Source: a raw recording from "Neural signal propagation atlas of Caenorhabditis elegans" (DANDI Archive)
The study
The authors activate single head neurons of immobilized, awake C. elegans one at a time with a cell-sized two-photon spot, usually about every 30 s, image calcium across the head, and compare signal propagation with the anatomical wiring.

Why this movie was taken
It is one of many recordings (113 wild-type-background animals) made to build the atlas; nobody chose this excerpt for what it shows, and it may be uneventful. Worm 75 is an L4 larva, strain AML462, with nuclear GCaMP6s (brighter when calcium rises) and the light-activated actuator GUR-3/PRDX-2 throughout its neurons. Small spots are neuronal nuclei; much larger blobs are probably not neurons. Left: fluorescence. Right: dF/F against the first 7 s, orange up, blue down, saturating at +/-91%, each frame averaged with the one before. A ring marks the aim from 3 s before each pulse, red during it: OLQDR at 7.4-7.9 s, URYDL at 38.2-38.7 s. Spinning-disk confocal, 2 volumes/s, 0-58.99 s; each frame is a maximum projection of about 25 planes, so depth is lost. No motion or bleaching correction: movement gives paired orange and blue edges, and a flash only during a pulse can be laser artefact. Scale not recorded.

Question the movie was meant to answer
Does calcium change in the targeted neuron or in other neurons around each pulse, and if so where, when and in which direction?

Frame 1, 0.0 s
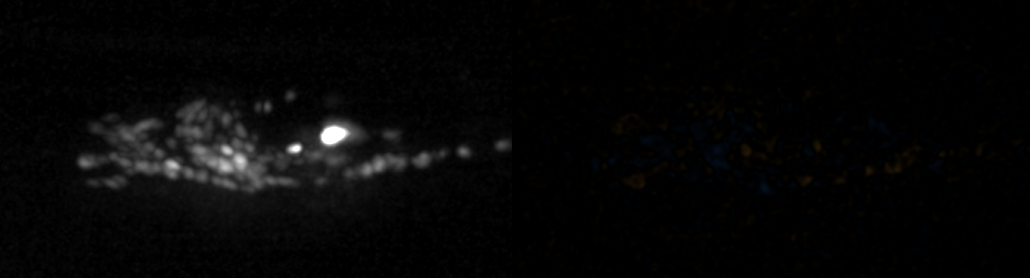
The worm's head nervous system is at rest before any stimulation, with its neurons near their baseline calcium. GCaMP6s confined to neuronal nuclei shows the head ganglia as a crowded group of spots packed around the pharynx. The file of nuclei trailing away is probably the retrovesicular ganglion and the start of the ventral nerve cord, which would put the nose at the opposite end. The large, very bright body behind the ganglia is probably not a neuron, perhaps a coelomocyte carrying a marker.

Most C. elegans neurons use graded potentials. Depolarization opens voltage-gated calcium channels, and the calcium rise reaches the nucleus with some delay. Signals pass between neurons through chemical synapses, gap junctions and extrasynaptic neuropeptides, so a partner may rise, fall or stay silent. Light on GUR-3/PRDX-2 should depolarize first OLQDR, a ciliated mechanosensory neuron of the nose, then URYDL, a presumed head sensory neuron, testing who follows them.

For now, the nuclei depart only faintly from baseline, slightly up along the ventral cord and slightly down in parts of the ganglia. This frame belongs to the baseline period, so small differences are expected; spontaneous activity, slight movement or noise could cause them. The awake animal's ongoing activity is the background for judging later responses.

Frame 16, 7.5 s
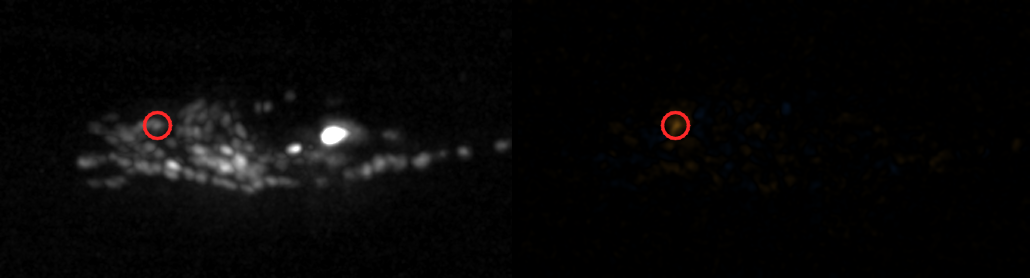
OLQDR is now under the two-photon pulse, and its nucleus is the only one standing clearly above baseline. At the centre of the target the fluorescence more than doubles within a single volume, after staying near baseline through the seconds before, so the change is locked to the light. If part of it is calcium, GUR-3/PRDX-2 has begun to depolarize OLQDR and calcium is entering through its voltage-gated channels. However, the pulse has only just begun, which is very early for calcium to reach the nucleus and for slow GCaMP6s to report so large a jump. The laser is more likely exciting GCaMP6s directly; a signal that persists or grows after the pulse would favour a real response.

No other neuron has convincingly responded. The faint rises and falls elsewhere match the baseline patches, which came and went and changed sign within a second or two, so those earlier differences were probably noise or slight movement rather than sustained activity.

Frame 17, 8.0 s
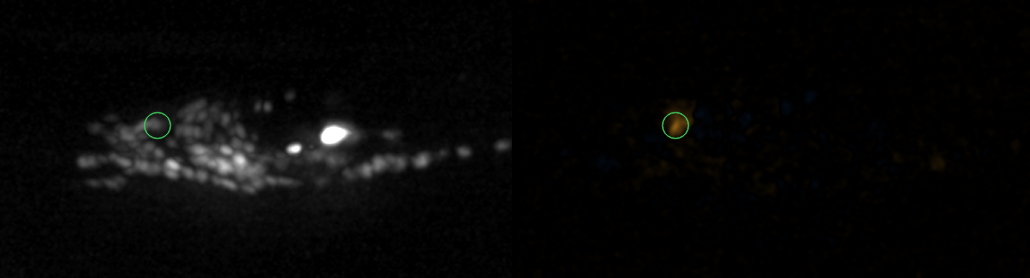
OLQDR stays above baseline as its pulse ends, but its fluorescence is already falling: the centre of the target, more than doubled at 7.5 s, is now raised by about 60%, and the rest of the nucleus by about 40%. The change map looks stronger and wider only because it averages this volume with the flash before it. The signal is therefore not building up as calcium alone would with slow GCaMP6s.

Much of the gain is probably still laser-excited fluorescence. It includes a soft halo reaching past the nucleus, which nuclear GCaMP6s should not produce, and part of this volume may have been scanned during the pulse. GUR-3/PRDX-2 could nevertheless be depolarizing OLQDR beneath the flash, and the next second or two, free of the laser, will be the better test.

Among other cells, one nucleus in the ventral cord is about a quarter brighter, beyond its baseline scatter of some 6%. One volume is too little to call it a follower, and the dips nearer the nose remain within baseline flicker, so no spread to partners is established.

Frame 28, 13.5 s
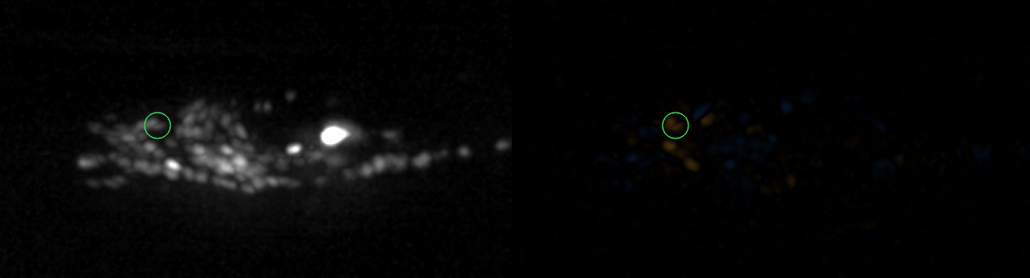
OLQDR keeps part of its gain after the light has gone. The flash and halo collapse within about a second, too fast for GCaMP6s, so they were mostly laser-excited fluorescence. From 8.5 to 12.5 s, however, the nucleus stays about a third brighter than before the pulse, at least a fifth up in every volume against a baseline scatter near 10%, and it reaches about 57% at 13.5 s. None of the other nuclei stepped up as much just after the pulse. A rise that dates from the pulse and outlives the laser fits calcium entry driven by GUR-3/PRDX-2, although one pulse after a seven-second baseline cannot exclude spontaneous activity.

Two elongated nuclei beside OLQDR and one just behind it begin to brighten between about 9 and 11 s and are up by roughly a third by 12-13.5 s. They lag OLQDR by one to three seconds, as followers excited through synapses, gap junctions or neuropeptides would, but spontaneously active cells could do the same. The ventral cord nucleus that brightened at 8.0 s stays up until about 10.5 s, then returns to baseline, a weaker candidate. Fast flicker rides on all these traces, and the dips farther back are still shallow, so neither following nor inhibition is proven.

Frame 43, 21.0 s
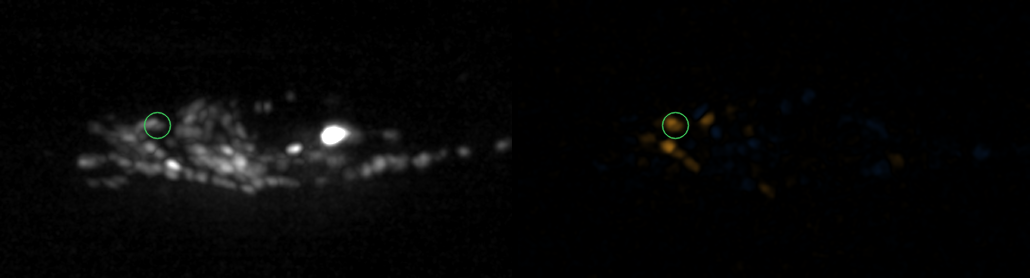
OLQDR continues its climb, from a little over half above baseline at 13.5-15 s to about 80% by 20-21.5 s, and the rise now fills its nucleus. No laser is on, so pulse-excited fluorescence cannot explain it, and the gain grows from the smaller rise left after the flash. Slow signalling could produce such a ramp: in I2 neurons, where GUR-3 normally works, the light response requires the peroxiredoxin PRDX-2, and redox signalling has been proposed to carry it [PMC9521893]. Feedback from other neurons, or spontaneous activity that happened to start at the pulse, could add to it or mimic it.

The nearer nucleus beside OLQDR and the one just behind it also drift upward, by roughly two thirds and a half, beneath a rapid flicker. The neighbour's fade at 18.5 s and return belong to that flicker, because a nucleus at the nose end of the ganglia dims and recovers in the same volumes. Slight movement in depth, or where the planes cut the nuclei, explains those swings better than common input; it does not explain the steady trend below them. A compact nucleus farther behind OLQDR has meanwhile dimmed by about a fifth.

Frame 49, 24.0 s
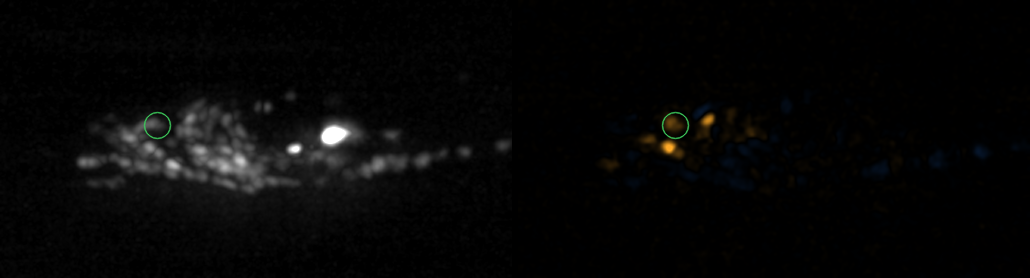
OLQDR holds its rise, with one weaker volume at 24.0 s, some 16 s after its pulse. A sustained gain without any laser fits continuing calcium entry or slow clearance, and its start at the pulse favours GUR-3/PRDX-2 drive over spontaneous activity without excluding it.

Two neighbours change faster. The nearer nucleus beside OLQDR and the one just behind it, which had been flickering together, jump to about double their baseline at 23.5-24.0 s. Shared input could do this, but a nucleus at the nose end of the ganglia brightens in the same volume at 23.5 s, the farther elongated nucleus fades, and a shallow band of dips appears along the lower edge of the ganglia. A prominent nucleus there also dims in the raw fluorescence. Simultaneous changes of both signs in cells so far apart fit a small displacement in depth better than a synchronous wave of excitation and inhibition.

The jump is therefore not a response, but the slower rise under the flicker, now near a doubling in the nearer neighbour, remains possible following. The band of dips is not evidence of inhibition.

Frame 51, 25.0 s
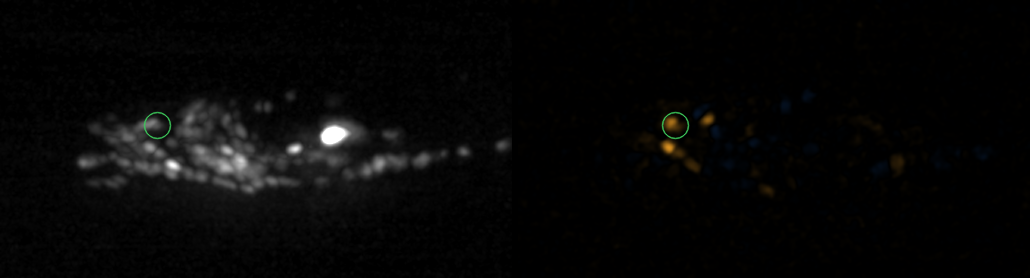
OLQDR recovers the little it had lost and is about double its baseline fluorescence at 25.0 s, so the easing at 24.0 s was a single weak volume rather than the start of its decline. The rise has now lasted some 17 s since the laser went off. Sustained calcium entry would fit, most simply begun by GUR-3/PRDX-2, with spontaneous activity still possible.

The neighbours that brightened together are already easing from their peak, the nucleus just behind OLQDR most steadily. At the same time, the band of dips along the lower edge of the ganglia mostly clears, the prominent nucleus there regains its raw brightness, and an elongated nucleus farther from OLQDR brightens. Such a quick, coordinated reversal favours a small tissue shift that partly relaxed over a wave of excitation and inhibition. OLQDR's own small wobble may share this cause. Beneath it, the nearer neighbour and the nucleus behind OLQDR stay well above where they began, so they remain candidate followers, none of them established.

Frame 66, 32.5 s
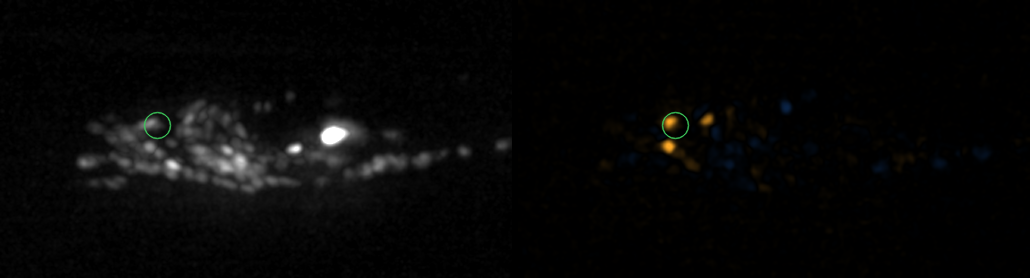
OLQDR keeps climbing slowly, about 25 s after its pulse: its gain grows from about 105% at 25 s to about 150% around 32 s. Calcium that is still entering, or only slowly cleared, would explain this. Outlasting the light does not argue against an evoked response here, because neurons targeted in most other recordings of this dataset that were compared also ramp up for ten seconds or more after their half-second pulses. The gain lies toward the nose side of the aim because the nucleus itself sits there; it grows in place, with less than a tenth of a nucleus of movement, so drift is a poor explanation.

The nearer neighbour and the nucleus just behind OLQDR flicker together, dimming at 26.0 and 31.0 s and brightening again in between, in step with a nucleus at the nose end of the ganglia. Displacement in depth, or the way the planes sample it, fits that shared flicker better than calcium following OLQDR. Its slow component differs: both nuclei have levelled near twice their baseline. The compact nucleus farther behind OLQDR has dimmed by about 30% without moving, so a real calcium fall is possible, although inhibition by OLQDR is not established.

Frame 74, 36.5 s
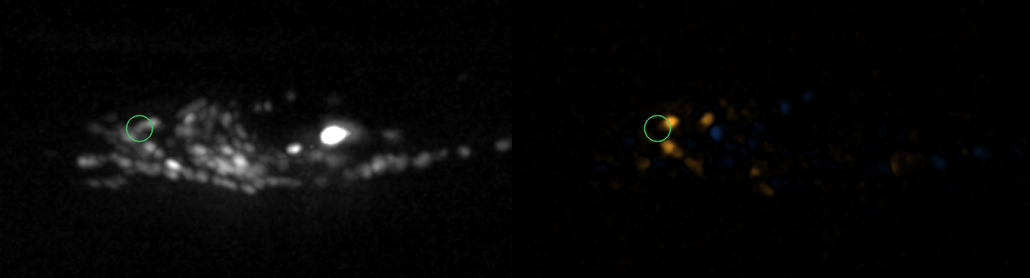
URYDL is near baseline just before its pulse. The aim has moved to it, one nucleus nearer the nose, and its interior shows no rise at 36.0-36.5 s. OLQDR's raised nucleus touches the edge of this target, so a later change there could be misassigned.

OLQDR is still edging upward nearly 30 s after its own pulse, from about 150% above baseline around 32.5 s to about 165% by 36 s; it looks level in the change map because that display is close to saturation. Sustained calcium entry or slow clearance would fit, as would a lasting spontaneous state. Its calcium is therefore not at rest for the coming test.

The nearer neighbour dims at 33.0 s, recovers by 34.0 s and dims again by 35.0 s, its rise spreading into the adjoining nucleus each time while shallow dips appear along the ganglia's lower edge. That repeat supports small shifts in depth over synaptic following. The compact nucleus beside the one just behind OLQDR has lost about 40% of its fluorescence. It dims steadily in place rather than exchanging brightness with its neighbour, and most nuclei have hardly faded, so a real calcium fall now looks likelier than displacement or bleaching; what causes it is unknown.

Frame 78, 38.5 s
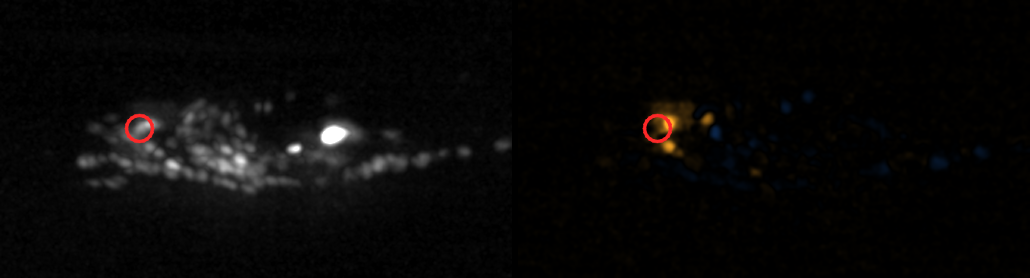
URYDL is now about 0.3 s into its pulse, and its whole target has brightened abruptly after staying flat through 38.0 s, nearly doubling at the centre. GUR-3/PRDX-2 may be starting to depolarize it, but this frame cannot show that. The averaged change map understates the jump on the nose-facing side, while a diffuse, flat haze extends over OLQDR and the tissue behind and above it, where there are no nuclei. Nuclear GCaMP6s should rise within nuclei and more slowly, so laser-excited or scattered fluorescence is the likelier source, as with OLQDR's flash at its own pulse. OLQDR shows no extra gain of its own in the raw fluorescence; what appears in the map lies within that halo and cannot be read as a response to URYDL.

No follower is established. The nearer neighbour had recovered by 37.0 s and stayed raised before the pulse; it now eases slightly as shallow dips become clearer along the ganglia's lower edge, repeating the earlier shift-like pattern. The dips behind OLQDR and in a few ventral cord nuclei were already present before the light, so the pulse did not start them.

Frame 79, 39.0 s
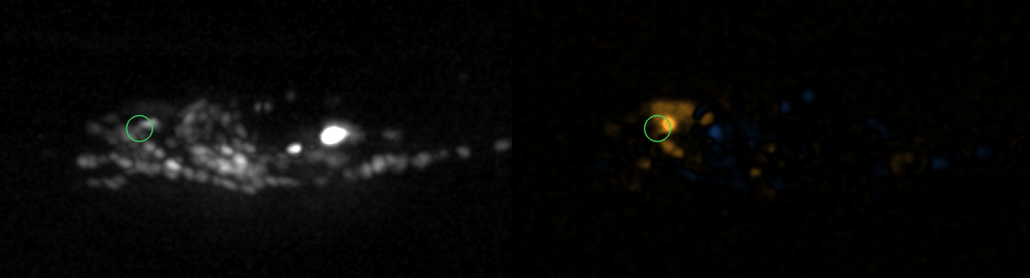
URYDL shows no calcium rise that outlasts its pulse, which ended about 0.3 s ago. The brightness that filled the target during the light has gone from the raw fluorescence, leaving its interior dim beside OLQDR's distinct nucleus. GCaMP6s bound to calcium should not switch off that fast, so most of that gain was laser-excited fluorescence; a slower response driven by GUR-3/PRDX-2 could still emerge.

The halo above OLQDR persists in the change map, partly carried over by averaging, though a faint raw haze suggests some planes of this volume were also scanned during the pulse. OLQDR's stronger rise sits within it and cannot yet be called a response to URYDL.

The nearer neighbour dims as its rise spreads into the adjoining nucleus, dips widen behind OLQDR, and a ventral cord nucleus gains a weak rim-like rise. These match the earlier shift pattern, so tissue movement remains likelier than excitation or inhibition; no follower is established.

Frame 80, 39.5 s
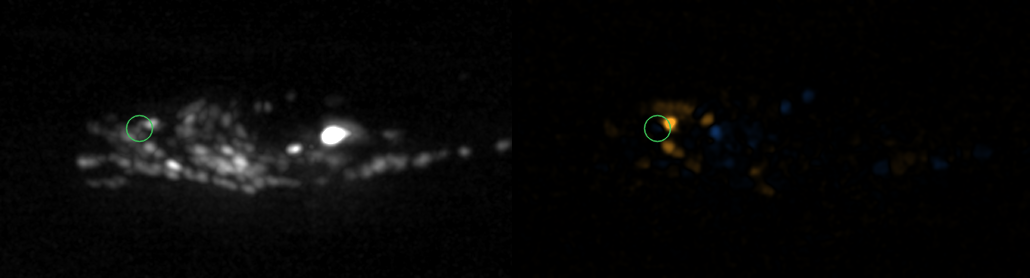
URYDL still shows no calcium rise about 1.5 s after its pulse began. Its interior, just below baseline at 39.0 s, now dips about a fifth below it. Bleaching by the pulse, or falling calcium, could cause such a dip in the cell that was lit; one volume does not show inhibition.

OLQDR stays strongly raised while the halo above it falls to about half in the change map, what averaging alone would carry over. Its nucleus therefore holds a gain that the fading laser-excited fluorescence cannot explain, though most of it was there before the pulse. If it exceeds the slow climb already under way, signalling from URYDL is possible, but so is light reaching OLQDR's own GUR-3/PRDX-2 at the target's edge.

The nearer neighbour strengthens as the rise in the adjoining nucleus weakens, and the dips along the ganglia's lower edge shrink. This again looks like a relaxing tissue shift, so no follower is established.

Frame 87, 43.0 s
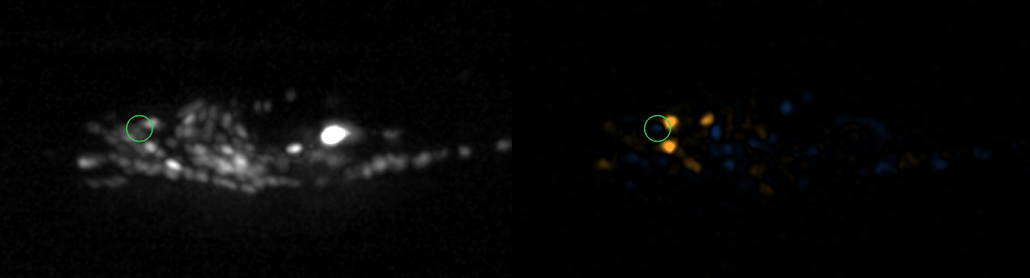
URYDL gives no calcium rise in the roughly 4.5 s after its pulse; it dims instead. Its nucleus drops about 20% within a second of the light going off and stays 15-30% down through 43.0 s, a larger step down across the pulse than any other measured nucleus makes. The flash showed that light reached the target, so a simple miss is unlikely. Bleaching is possible, as is a real fall in calcium, through receptor signalling or inhibitory input; one pulse cannot separate them. If GUR-3/PRDX-2 depolarized URYDL, nuclear GCaMP6s does not report it yet.

OLQDR stays strongly raised after the halo clears by 40.0 s, at about 190% above baseline against about 165% just before URYDL's pulse. This continues its earlier slow climb with no clear change of slope, so it gives no sign of a separate response to URYDL.

The nearer neighbour brightens at 40.0 s, dims into the adjoining nucleus at 41.0 s, then builds to one of its strongest volumes at 43.0 s. Delayed excitation is possible at that peak, but the flicker predates URYDL's pulse and the lower-edge dips again accompany its dimming, so it cannot be assigned. The compact nucleus farther behind OLQDR is now down by half, continuing a fall that began long before this pulse.

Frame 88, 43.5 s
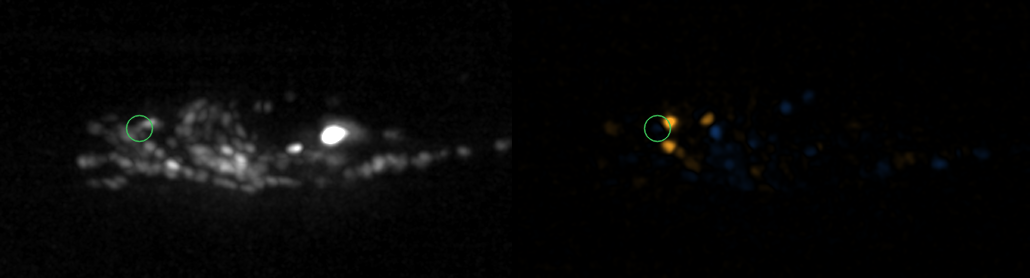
The head tissue appears to shift slightly again, and this undercuts the neighbour's peak at 43.0 s as a response to URYDL. Within half a second the nearer neighbour's nucleus dims sharply in the raw fluorescence while the adjoining nucleus brightens a little. Calcium-bound GCaMP6s normally takes longer to decay. Several nuclei in the ganglia dim or blur at the same moment, some nearer the nose change shape, and the lower-edge dips return. Nuclear centres barely move sideways, so a shift in depth, or a change in where the imaging planes cut the nuclei, is plausible; nothing here shows what moves the tissue. A small calcium change beneath it cannot be excluded.

OLQDR remains raised, but its nucleus also dims and smears toward the nose, so its volume-to-volume changes are partly shaped by the same effect. URYDL stays about 15% below baseline about 5 s after its pulse, with no late calcium rise. No follower or inhibited partner is established.

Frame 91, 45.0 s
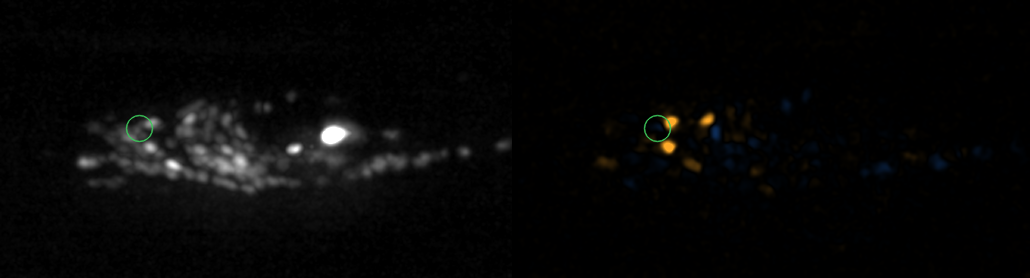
The head tissue probably moves back from its latest shift, and the nearer neighbour's rise returns with it. The averaged rise dims further by 44.0 s as it spreads into the adjoining nucleus, then recovers within a second and is compact and as strong as OLQDR's by 45.0 s. Nuclei across the ganglia sharpen again, the lower-edge dips shrink, and the nucleus just behind OLQDR brightens. Such a rapid fall and recovery across many cells fits nuclei moving out of and back into position better than calcium leaving and re-entering them. However, both nuclei return at least as strong as before the shift, so a slow calcium rise could lie beneath the movement; it began before URYDL's pulse and cannot be assigned to it.

OLQDR recovers too, to about three times its baseline fluorescence, and its underlying climb continues. URYDL remains about 20% below baseline more than 6 s after its pulse, without a delayed rise, and no follower is established.

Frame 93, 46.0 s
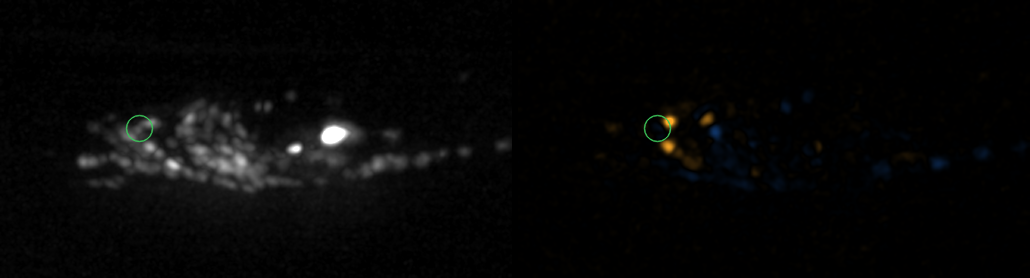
The head tissue probably shifts again, undoing the recovery seen at 45.0 s. The nearer neighbour dims in the raw fluorescence by 45.5 s while the adjoining nucleus brightens, and it partly recovers by 46.0 s, when its averaged rise still spreads into that nucleus. The nucleus just behind OLQDR dims and recovers on the same schedule. Changes this fast and reversible, with a wide band of shallow dips returning along the lower edge of the ganglia, fit displacement better than calcium clearance or a wave of inhibition.

OLQDR stays raised, but it does not keep step: its nucleus is still sharp at 45.5 s, then dims and blurs at 46.0 s as the neighbour recovers, and two ventral cord nuclei dip with it. Nuclei at different depths, caught at different moments of each sweep, could be affected in different volumes, and so brief falls in OLQDR cannot be read as calcium leaving. URYDL remains below baseline almost 8 s after its pulse began, although the dip is getting shallower; neither a delayed response nor a follower is established.

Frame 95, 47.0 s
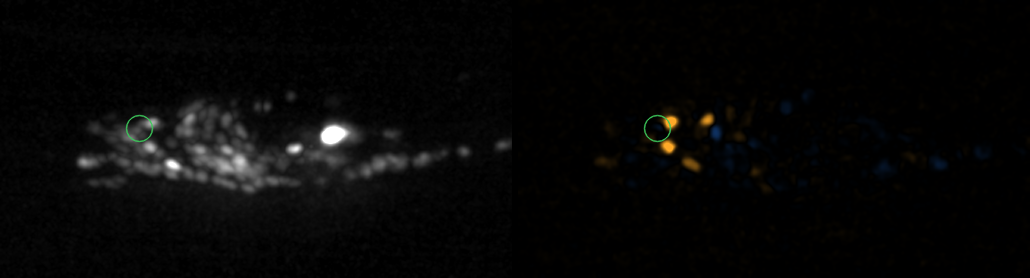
The head tissue probably settles back once more, and the raised nuclei regain their shape together. By 47.0 s OLQDR and the nearer neighbour are compact and slightly stronger, and the neighbour's rise no longer spreads into the adjoining tissue. The nucleus just behind OLQDR also strengthens. The elongated nucleus farther along changes most: its diffuse rise, edged by a dip, tightens into a clear rise that fills the nucleus, brighter in the raw fluorescence, while the lower-edge dips shrink. Return into position explains this joint sharpening better than calcium entering several cells at once.

Still, OLQDR and the nearer neighbour come back at full strength after each shift, so a sustained calcium rise probably underlies the movement, although slow drift could also maintain it. Because both rises began before URYDL's pulse, neither marks a follower. URYDL keeps only a shrinking weak dip almost 9 s after its pulse began, with no delayed excitation and no convincing inhibition.

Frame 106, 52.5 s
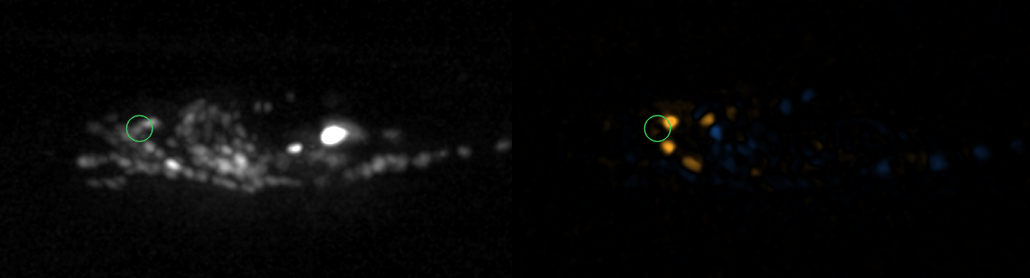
OLQDR and its nearer neighbour hold their raised state. OLQDR averages a little over three times its baseline fluorescence, the highest so far, and the neighbour about two and a half times. The flicker has not quietened: the neighbour still swings from about 70% to 180% above baseline between successive volumes at 47.5-48.5 s and eases again at 52.5 s, in step with a nucleus at the nose end of the ganglia. The averaged level holds through it, so a sustained calcium component, from lasting entry or slow clearance, is likelier than a change of position. The farther elongated nucleus, up about 20% before URYDL's pulse, now holds near 50% and could be a delayed follower or an independent riser.

The compact nucleus behind OLQDR stays down by about 60%. Several ventral cord nuclei are down by a quarter to a third while others between them are not, so uniform bleaching explains those dips poorly; falling calcium is possible, but no pulse-locked onset links them to either target.

URYDL climbs out of its dip, crosses baseline near 48 s and is about 10-15% above it by 51.5-52.5 s. Its dimming lasted about 9 s. Recovery argues against bleaching alone, though a slow calcium rise over a bleached nucleus would look similar.

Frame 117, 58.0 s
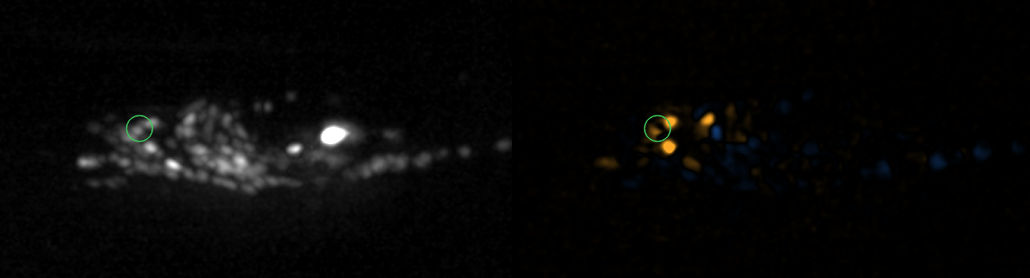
URYDL is now clearly above baseline, about 20 s after its pulse. The rise seen at 51.5-52.5 s was its start: apart from weak volumes such as 53.5 s it builds steadily, to about 45% at 58.0 s, and a compact nucleus now stands out in the raw fluorescence at the middle of the target, where the cell had been dim. It brightens in place, and the surrounding nuclei have moved by only a small fraction of their width, so drift is a weak explanation. Calcium is probably rising slowly, as OLQDR's did, through delayed GUR-3/PRDX-2 signalling, network input or spontaneous activity. The 9 s of dimming before it makes this a slower and less certain response than OLQDR's.

OLQDR eases by 57-58 s but remains nearly three times its baseline. The nearer neighbour and the nucleus behind OLQDR dim together at 57.0 s and recover by 58.0 s, again fitting shared flicker over an unchanged level. A nucleus nearer the nose comes and goes on the same schedule, so it is not a convincing follower. The dips behind OLQDR and in the ventral cord persist without a new change at this time.

